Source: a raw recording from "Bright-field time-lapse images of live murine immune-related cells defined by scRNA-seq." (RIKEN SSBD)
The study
The depositors filmed single live mouse cells in bright field (Nikon Ti2-E, 20x objective), then isolated each with an automated cell picker and assigned its type by single-cell RNA sequencing. One set covers three cell lines (T cell, leukemia, hematopoietic progenitor); the other covers primary peripheral blood mononuclear cells (CD4+ T, CD8+ T and B cells).

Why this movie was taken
It is one of many in the primary blood set, collected to pair live-cell images with a sequencing-defined type; it was not chosen for any event. The cell was typed as CD8+ T. There is one greyscale transmitted-light panel, in one focal plane; brightness is optical contrast and depends on focus, with no fluorescent marker. 30 frames, 1 min apart, 0 to 29 min. The field is 32 x 32 µm, enlarged 4x (bicubic) from 100 x 100 px (0.32 µm per pixel) to 0.08 µm per pixel as shown, with fixed contrast and no frames dropped or averaged. The crop appears re-centred on the cell in each frame (inferred), so travel cannot be measured. Any other cell in view is of unknown type. No treatment or control is recorded; medium, temperature and substrate are unknown.

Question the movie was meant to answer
What do the outline, size and internal bright-field texture of this cell look like over 29 min, and do they change?

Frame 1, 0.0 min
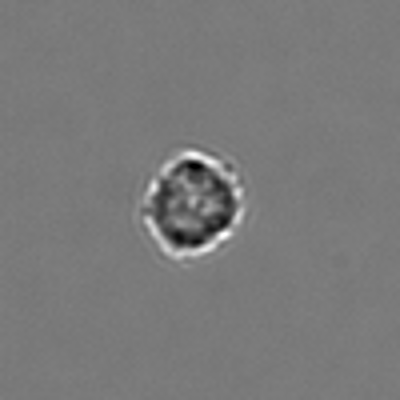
This is a single primary mouse CD8+ T cell, typed afterwards by sequencing. Known from other work, a circulating CD8+ T cell is mostly nucleus, wrapped in a thin cytoplasm holding a few mitochondria and other organelles. Beneath its membrane, an actin-myosin cortex sets the tension that keeps it round and supports short microvilli. When chemokine, adhesion or antigen signals polarise that cortex, the cell pushes out a leading edge and trails a uropod; without them it tends to stay compact. The recording asks whether this cell's outline, size and texture hold or change over 29 min, with no known stimulus.

At the start the cell is compact and unpolarised, about 8 to 8.5 µm across including its bright refractive edge, a size fitting a small, probably resting lymphocyte. It has no lamellipodium or uropod, and its sharp boundary gives no sign of lysis. The outline is slightly angular, with a small dark spot at one shoulder and an interruption of the bright edge on the opposite flank, which could be small surface projections or attached particles. The mottled interior probably combines condensed chromatin with overlying organelles, but unlabelled contrast at one focal plane cannot separate them. One frame cannot show whether the cortex is active.

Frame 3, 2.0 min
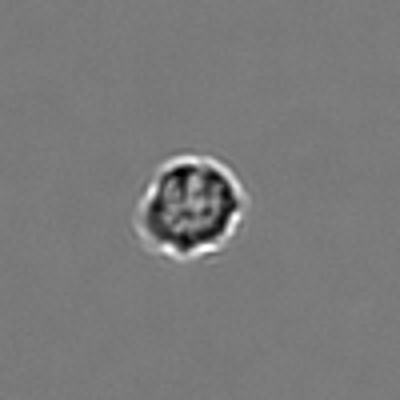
The cell's surface is mobile: its outline changes every minute while it stays a compact body of about 8 to 9 µm. The angular contour of the start becomes roughly pentagonal by 1 min, and the bright edge on one flank already fades there into a low swelling. By 2 min the upper contour is rounder and the swelling has become a shallow, faint-edged bulge along the lower part of that flank, beside a small point at the lower pole that was a corner at 1 min. An actin-myosin cortex whose tension varies locally would let the membrane swell where it is weak and draw in where it contracts, so modest cortical remodelling is a likely cause. None of these protrusions yet amounts to a leading edge or uropod.

The internal mottling is also rearranged, with no recognisable layout carried over from 1 to 2 min, and a bright granule seen at 1 min is gone at 2 min. Chromatin is unlikely to reorganise this fast, so organelle movement, or a loosely attached cell rolling and changing what lies in focus, is more probable. Rolling could also explain part of the outline change, and would account for the original shoulder spot disappearing from its place.

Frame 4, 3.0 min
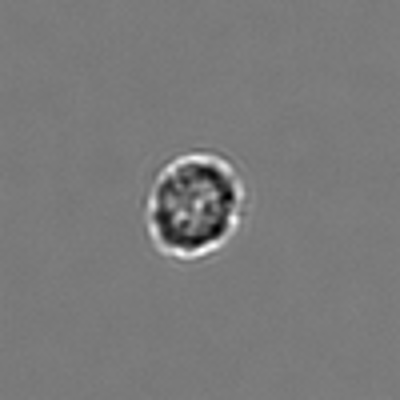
The cell has taken its bulge back in and returned to a compact, smooth oval, so the protrusion lasted only a minute or two and did not grow into a leading edge. The faint-edged swelling on the lower flank is gone and the small point beside it has flattened to a slight undulation. The cell narrows from about 9 to 7.5 µm across while its other dimension stays near 8.5 µm. In other cells, actin reassembling under a swollen membrane, followed by myosin contraction, pulls blebs back within a minute or two. That would fit here, though a small ruffle folding back, or the bulge turning out of the focal plane, could look the same.

The interior is again rearranged, with two small bright granules now in focus, so organelle movement or rolling remains possible. A break in the rim persists on the flank opposite the former bulge, which weakly argues against a large rotation. The continuous boundary still gives no sign of lysis.

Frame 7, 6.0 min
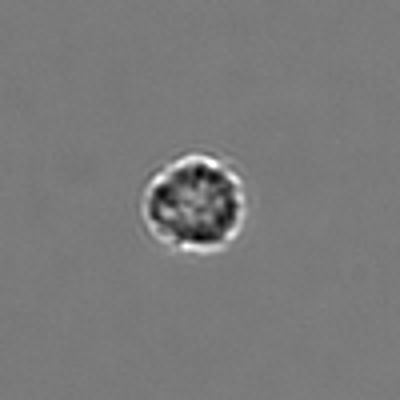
The cell keeps remodelling its surface without choosing a front. At 4 min its outline is angular, with shallow, faint-edged swellings at one shoulder and on the opposite lower flank. By 5 min these have smoothed away and the cell is a broad, slightly tilted oval, about 9 µm across. At 6 min it is rounder, near 8 µm, with a low swelling beside a notch in its rim, on the same lower flank that bulged at 2 min. Protrusions that vanish within about a minute suggest brief, local weakening and retightening of the actin-myosin cortex. The return to one flank could mean a patch that gives way repeatedly, or chance, since the same membrane cannot be followed. A migrating T cell would be expected to stabilise one leading edge and a uropod, and neither forms here.

The rim break seen at 3 min is gone by 5 min, so it no longer argues against rotation. The internal mottling also changes each minute, so rolling or focus shifts could explain part of the outline change. The overall size shows no sustained swelling or shrinkage.

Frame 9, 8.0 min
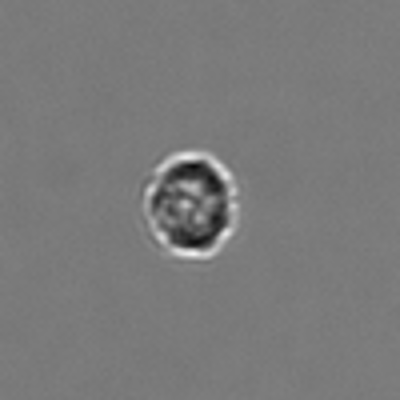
The cell has drawn in its low swelling and settled into a slightly elongated oval, again without choosing a front. The swelling and its rim notch are gone by 7 min, when the cell is angular and measures about 7.6 by 8.7 µm, compared with about 8 µm each way at 6 min. At 8 min it keeps nearly those proportions with a smoother contour. Its projected area is about the same, so this looks like redistribution under cortical tension, or a tilt of a non-spherical cell, not swelling or shrinkage.

A small bead-like interruption of the rim appears on one flank at 7 min and is still roughly there at 8 min, perhaps a short surface projection or a fold. The interior has also coarsened since 6 min, from fine mottling to a few broader pale patches inside a dark periphery. Much of that layout is the same at 7 and 8 min, the first minute in which it clearly holds. The cell has therefore not rolled far in that minute, and moving organelles or a slight focus change can account for the remaining differences.

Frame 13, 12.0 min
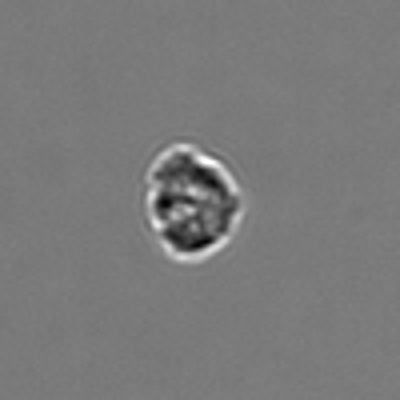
The cell has made its most pronounced shape change so far, pushing out a pointed projection and then largely withdrawing it without polarising. Faint-edged swellings distort one side at 9 min, and the cell is nearly round at 10 min, about 8 µm across. By 11 min it is wedge-shaped, with a short point on one flank enclosing a dark spot. At 12 min that point is a blunt corner, while a paler swelling fills the adjacent pole, beside a notch in the rim. A local cortical weakening that retightens, with swelling at another site, would fit, as would a brief actin-driven protrusion.

The pale central patches and a bright granule near the opposite flank stay in roughly the same places from 10 to 11 min, so rolling alone probably does not explain the wedge. The cell is now about 7.8 by 9.6 µm, its most elongated yet, but one frame cannot distinguish early polarity from another passing deformation.

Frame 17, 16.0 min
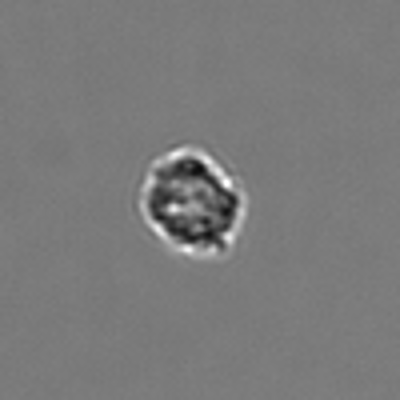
The cell keeps the long axis it gained at 12 min for several minutes, yet still does not build a stable front and rear. Its length eases from about 9.6 to 9 µm at 13 min, with a dark spot on one lower flank and a beaded edge opposite. At 14 min it is a smoother oval, still about 9 by 7.6 µm along the same axis, with a faint, broken rim over the upper pole. At 15 min it tapers toward that pole, which has a paler tip. By 16 min the taper is blunted, the long axis has swung by about 30°, and a short projection with a dark streak running into it has appeared at the opposite lower shoulder. Repeated yielding of one pole could mean a cortex that stays weaker there for a few minutes, or simply a lopsided cell lying still. Brief actin-driven protrusions would also fit.

A bright granule and neighbouring pale patches stay near the same flank throughout, although their contrast varies. That weakens rolling as the main explanation over this interval, though small tilts and focus shifts remain possible. The outline shows no sustained swelling or shrinkage.

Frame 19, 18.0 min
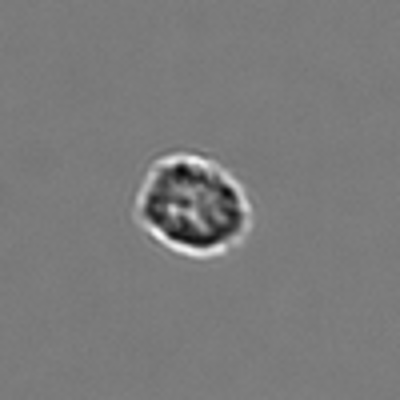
The cell withdraws its lower-shoulder projection within a minute and deforms elsewhere, so its cortex stays active without settling on a front. By 17 min the projection and its dark streak are gone, and the cell is roughly pentagonal, with a sharp corner at the upper pole and a low, faint-edged swelling on one flank beside a rim notch. At 18 min the corner has rounded off and the cell is a tilted oval, about 7.7 by 9.4 µm, nearly as elongated as it was at 12 min but along a different axis. A faint-edged area remains lower on the swollen flank, next to a rim break. This could be the same weak cortical patch shifting along the surface or a new one; a small tilt could also move it.

The bright granule is lost among several pale spots at 17 min, but a similar one lies near the same flank at 18 min, now beside a pale streak. Organelle movement or a brief focus change probably explains this better than a full roll. The cell shows no clear sustained swelling or shrinkage.

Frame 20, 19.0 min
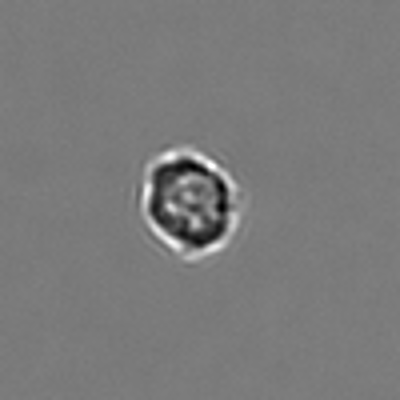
The cell draws in its long axis and yields across it, taking up a roughly hexagonal shape with no front or rear. The axis that was longest at 18 min shortens from about 9.4 to 8.6 µm, while the width across it grows from about 7.7 to 8.4 µm. The cell does not round up: its long axis has swung by about 35° and it still measures about 7.6 by 8.9 µm. The faint-edged patch on the lower flank is gone. A small rim gap with a dark spot now lies higher on that side, and a slight step interrupts the rim at the lower pole. Cortical contraction that pulls in one weak area while others yield would fit, and the dark spot may be a short projection or fold.

The projected area looks slightly smaller, but a cell that contracts sideways may thicken, so this is not evidence of volume loss. The dark periphery is broader and more even around a pale-spotted centre, consistent with such thickening or a focus shift. A bright granule stays near the same flank while the pale streak gives way to separate spots, which argues against a large roll but allows a tilt.

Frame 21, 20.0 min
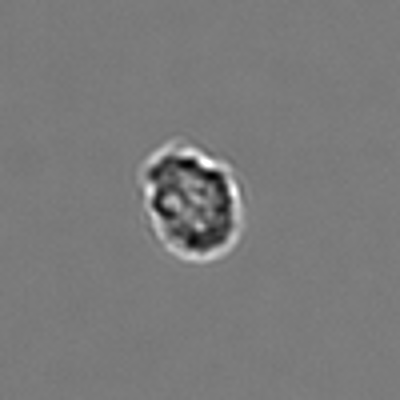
The cell pushes a broad bulge from its upper shoulder, the most distinct swelling since the wedge at 11 to 12 min. The bulge has a fainter edge that steps out past the neighbouring rim, and the surface dents inward on both sides of it. Contracting cortex beside a weak patch could force cytoplasm outward like this, as in blebs of other cells. A brief actin-driven ruffle, partly out of focus, could look the same. The bulge lengthens the axis the cell already had at 19 min, to about 10 µm by 7.5 µm across, its most elongated shape so far, but one frame cannot show whether this shape will stabilise as a front.

The rim gap and dark spot on the opposite flank are no longer seen, so that projection or fold was either brief or has left the focal plane. Where a bright granule lay, a larger pale disc now sits within a dark crescent. This may be a vesicle, or the same granule defocused. It and a second pale spot keep roughly their positions, arguing against a large roll.

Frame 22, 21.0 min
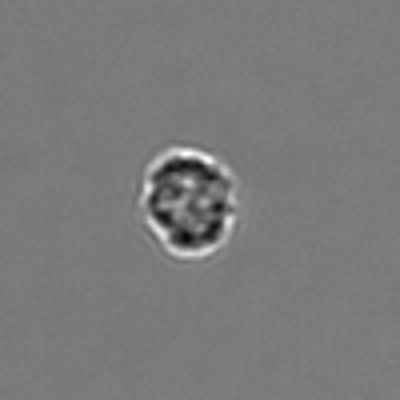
The cell pulls its upper-shoulder bulge back within a minute, so this too was a passing deformation and not the start of a front. The stepped, faint edge is replaced by a continuous bright rim, the dents beside it have smoothed out, and the cell shortens from about 10 to 9 µm while its width hardly changes. Cortex reassembling under the swollen membrane and contracting would fit, as would a ruffle folding back or a slight tilt.

The opposite flank now yields slightly, with a low, faint-edged swelling above a rim gap and a dark spot. A similar gap and spot lay on that side at 19 min and were not seen at 20 min, so one projection or fold may have moved out of focus and back, or a second may have formed there. The pale disc has broken up into a streak and dark patches, making a stable vesicle held in focus less likely. Part of the internal pattern still matches in place, which weakly argues against a large roll.

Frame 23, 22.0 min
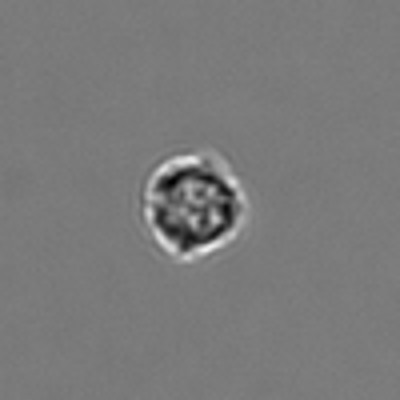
The cell bulges at a new place, the upper shoulder on the side that was beginning to yield at 21 min and away from the 20 min bulge, so its cortex still has no fixed front. The new swelling is low and faint-edged, stepping out beyond a sharp gap in the bright rim with a small dark spot at its base. A bleb over locally weakened or detached cortex would fit, as would a thin actin-driven ruffle. The weak patch may have shifted along the surface, or a tilt may have carried it there.

The lower pole, rounded a minute ago, narrows to a blunt point with the dark patch tapering into it, and the flank below the bulge forms a low corner where the rim gap was. The cell widens from about 7.6 to 8.4 µm with its length little changed, too brief a difference to call growth. The internal pale patches have rearranged, so some rotation or a focus change cannot be excluded.

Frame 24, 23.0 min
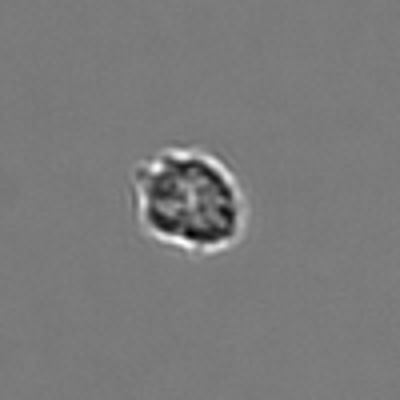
The cell retracts the shoulder bulge seen at 22 min and projects from the opposite upper shoulder, the one that bulged at 20 min, so its active side switches within a minute. A continuous bright rim replaces the old faint-edged bulge. The new projection is small, with a dark tip beside a bright bead and a gap in the rim. Local cortical weakening followed by retightening elsewhere would fit, as would a short actin-driven protrusion. Rotation carrying the old bulge around is less likely, because part of the internal pattern stays in place. The lower blunt point has flattened into a shallow dent with a rim notch, and no matching point appears elsewhere.

Including the projection, the cell now spans about 10 µm along its tilted long axis and 8 µm across it. It was similarly elongated at 12 to 15 min and at 20 min without forming a uropod, so this is not yet evidence of stable polarity. Within the partly retained pattern, the pale spots give way to a central streak and broader dark patches, probably through tilt, focus change or organelle movement. The cell body shows no clear swelling or shrinkage.

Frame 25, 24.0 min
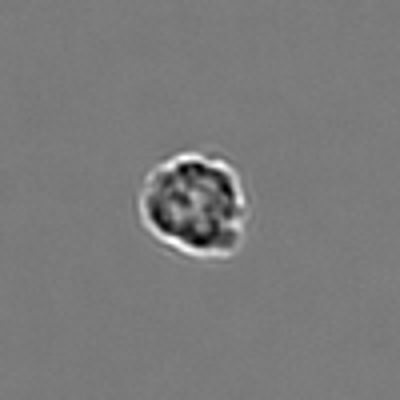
The cell withdraws its upper-shoulder projection and swells at the opposite lower flank, so its active side switches ends again within a minute. A rounded, fainter-rimmed shoulder replaces the dark-tipped projection. The new lobe is about 2 µm across, set off from the body by a bright bead and a rim gap. Its interior is an even grey, smoother than the mottled body though not paler on average, as expected if cytoplasm with few organelles had flowed into a bleb over weakened cortex; a thin, actin-driven ruffle could look similar.

A half-turn could in principle have carried the old projection across, since both have a bead and a gap beside them. However, much of the internal pattern stays in place and does not match when turned by half a circle, which argues against this. The lower-pole notch has smoothed out and a shallow dent has formed at the upper pole. The cell still spans nearly 10 µm along its tilted long axis, but its protruding end has reversed, so the elongation at 23 min was not the start of stable polarity.

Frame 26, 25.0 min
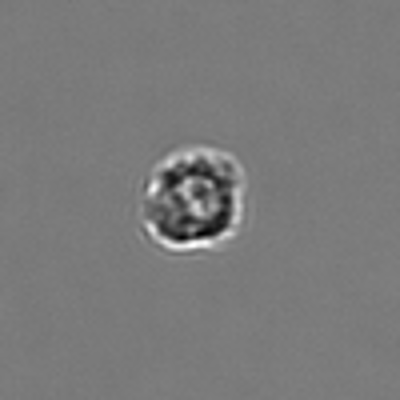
The cell takes back its lower-flank lobe within a minute, while its surface yields at two other places. The lobe, bright bead and rim gap are replaced by a rounded corner with a continuous rim, and the old long axis shortens from about 9.5 to 8 µm. The shoulder above that flank now bulges, with a faint edge around a small dark spot, so the cell widens across its old axis from about 8 to 9 µm. On the opposite flank the rim is interrupted beside a bright bead, and pale, smooth material reaches the edge. Cortex retightening under the old lobe while weakening elsewhere would fit, as would small ruffles.

The interior changes completely, to a pale, broken ring around a dark spot inside a dark periphery, and the upper rim becomes broad and diffuse. A tilt or focus shift probably contributes, and without a trackable landmark, rolling that carried the old lobe to either new site cannot be excluded. The projected area is nearly unchanged, so the shorter axis reflects redistribution or reorientation, not volume loss.

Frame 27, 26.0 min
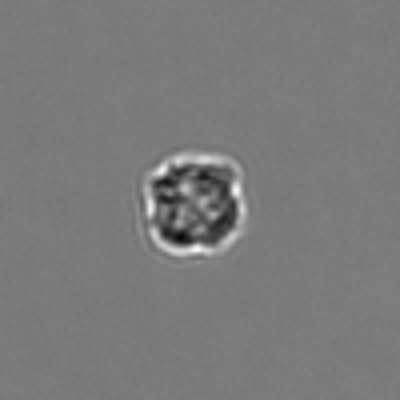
The cell seals the open flank and draws its surface into a squarish, four-lobed outline, still without a front. At 25 min smooth, pale material reached the edge beside a bright bead; a nearly continuous rim now runs there, fitting cortex retightening under a weak patch, though a ruffle folding back or a tilt could look the same. The shoulder opposite keeps its low bulge, now with a bright-edged dent below it. New shallow dents appear at the lower pole and the other upper shoulder, where the rim steps out slightly. Several contracting patches with softer cortex between them would produce these corners.

The cell stays about 8 to 8.5 µm from side to side, so it has changed shape without clear swelling or shrinkage. The pale ring has broken into scattered spots and the upper rim is sharper, supporting a tilt or focus change at 25 min. No internal feature can be matched securely to the minute before, so a roll that contributed to the new outline cannot be excluded.

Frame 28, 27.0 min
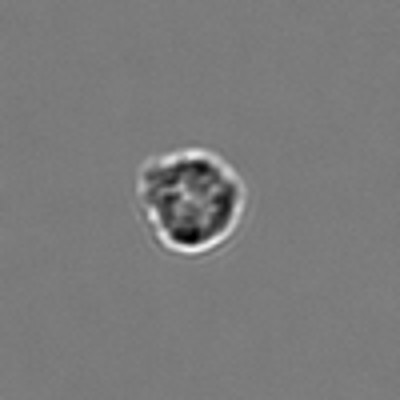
The cell gathers its four-lobed outline into one asymmetric bulge, at the upper shoulder where the rim was beginning to step out at 26 min. That step has grown into a broad, faint-edged swelling about 4 µm wide at its base, bounded by a rim gap above and a bright bead below. Meanwhile the dents at the lower pole and below the opposite shoulder have smoothed into a continuous bright rim. Cortex tightening around most of the body could push cytoplasm out through one weaker patch. Bulges stood at or near this shoulder at 20 and 23 min too, but the interior has been rearranged since, so it may not be the same piece of cortex.

Dark and pale streaks extend into the swelling, unlike the smooth lobe at 24 min, so organelles may have moved in with the cytoplasm. A fresh, organelle-free bleb is less likely, but a ruffle partly out of focus remains possible. The dark patch near the lower pole is more compact, but most of the internal pattern has changed, so some rolling or tilt remains possible. At about 8.5 to 9 µm across, the cell shows no clear growth, and one frame does not establish a front.

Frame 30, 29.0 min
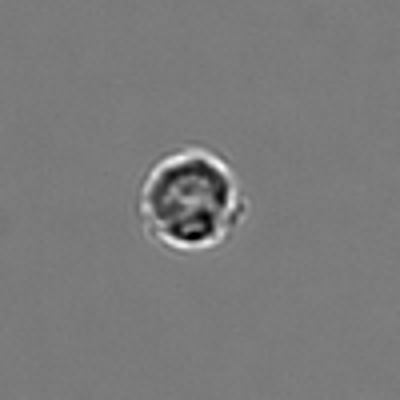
The cell ends the recording as it began, compact and without a front, having pulled in its upper-shoulder bulge by 28 min. Its outline there is many-cornered and about 8.5 µm across, with a small dark spot just outside the rim near the lower pole. By 29 min the body is smoother, about 7.7 by 8.1 µm, its smallest outline in the recording. A thin, faint-edged projection with two dark spots stands about 1 µm off one flank, while a low swelling opens beside a rim gap opposite. These could be small blebs or ruffles; the spotted one might also be an attached particle that moved along the surface or was carried round by a turning cell.

The dark area at the lower pole now encloses a pale oval that may be a vesicle or a focus effect. Little else inside matches 28 min, so a roll in this last minute cannot be excluded, and one smaller frame is not evidence of shrinkage. Over 29 min, the outline changed nearly every minute without sustained growth, shrinkage or lysis, while the texture alternated between minutes of rearrangement and a steadier stretch from about 7 to 18 min. An active but unpolarised cortex probably explains much of this, with tilt and focus contributing.

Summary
A circulating CD8+ T cell is known to be mostly nucleus in a thin cytoplasm, held round by an actin-myosin cortex. Unless outside cues polarise that cortex, the cell tends to stay compact. Here the cell remained compact, about 8 to 9 µm across, but reshaped almost every minute. A shallow bulge that began at 1 min and grew by 2 min was gone by 3 min. The cell became wedge-shaped at 11 min, reached 7.8 by 9.6 µm at 12 min and kept much the same long axis until 15 min. Later protrusions were more distinct: an upper-shoulder bulge at 20 min, a dark-tipped projection at 23 min, a smooth lobe on the opposite lower flank at 24 min and a broad swelling at 27 min. Each of these was gone a minute later, and no leading edge or uropod stabilised. By 29 min the body was nearly round, with a small spotted projection beside it. Local weakening and retightening of the cortex probably drove much of this, but brief actin-driven ruffles, tilt and focus shifts remain possible.

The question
The movie answers this partly. It answers clearly for outline: the cell is slightly angular at 0 min, a smooth oval at 8 min, bulged at 20 and 24 min and nearly round at 29 min, so its shape changes repeatedly and reversibly. The edge moves about 0.24 µm per minute on average, against 0.11 µm in a round CD4+ T cell of the same set, so this is more than measurement noise. Another CD8+ T cell of the set keeps a front and a tail and is far more elongated (mean aspect ratio 1.6, against 1.1 here). Projected size shows no sustained trend; the area stays between about 47 and 58 µm², though volume cannot be measured from one plane. Texture changes in episodes. The internal layout is largely kept from minute to minute between about 7 and 18 min, but is rearranged in most of the first 7 min and after 24 min. The cause of the rearrangements stays unresolved, because organelle movement, rolling, tilt and focus look alike without labels.

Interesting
1. Protrusions switch sides within a minute, most clearly from 23 to 24 min, when the interior stays largely in place, so a half-turn of the cell is unlikely. This could mean a contractile cortex without a polarity cue. I am fairly sure of the switching, less sure of the cause. In cytotoxic T cells depleted of Arp3, blebs grow in about 19 s and retract in about 32 s, while control cells showed none [PMC7028084], so one frame per minute could miss whole cycles and cannot tell blebs from ruffles. Imaging every few seconds with an F-actin or myosin reporter in a tethered cell, with and without blebbistatin, Arp2/3 inhibition and chemokine, would test it.

2. The lobe at 24 min is smoother than the body, though not paler, whereas the 27 min swelling contained streaks. The cell might make both organelle-poor blebs and swellings that organelles enter. Confidence is low, as focus could explain the difference. Membrane, F-actin and mitochondrial labels in a focal series would show whether actin is initially absent and whether organelles enter.

3. The cell keeps a long axis for several minutes, from 12 to 15 min, with one pole repeatedly yielding while the interior stays in place. It could be a weak, transient polarity that failed to stabilise, or a lopsided cell lying still. I am fairly sure of the axis, unsure of its meaning. Labels for F-actin and for ezrin-family proteins or the centrosome would show whether a front and rear briefly formed.

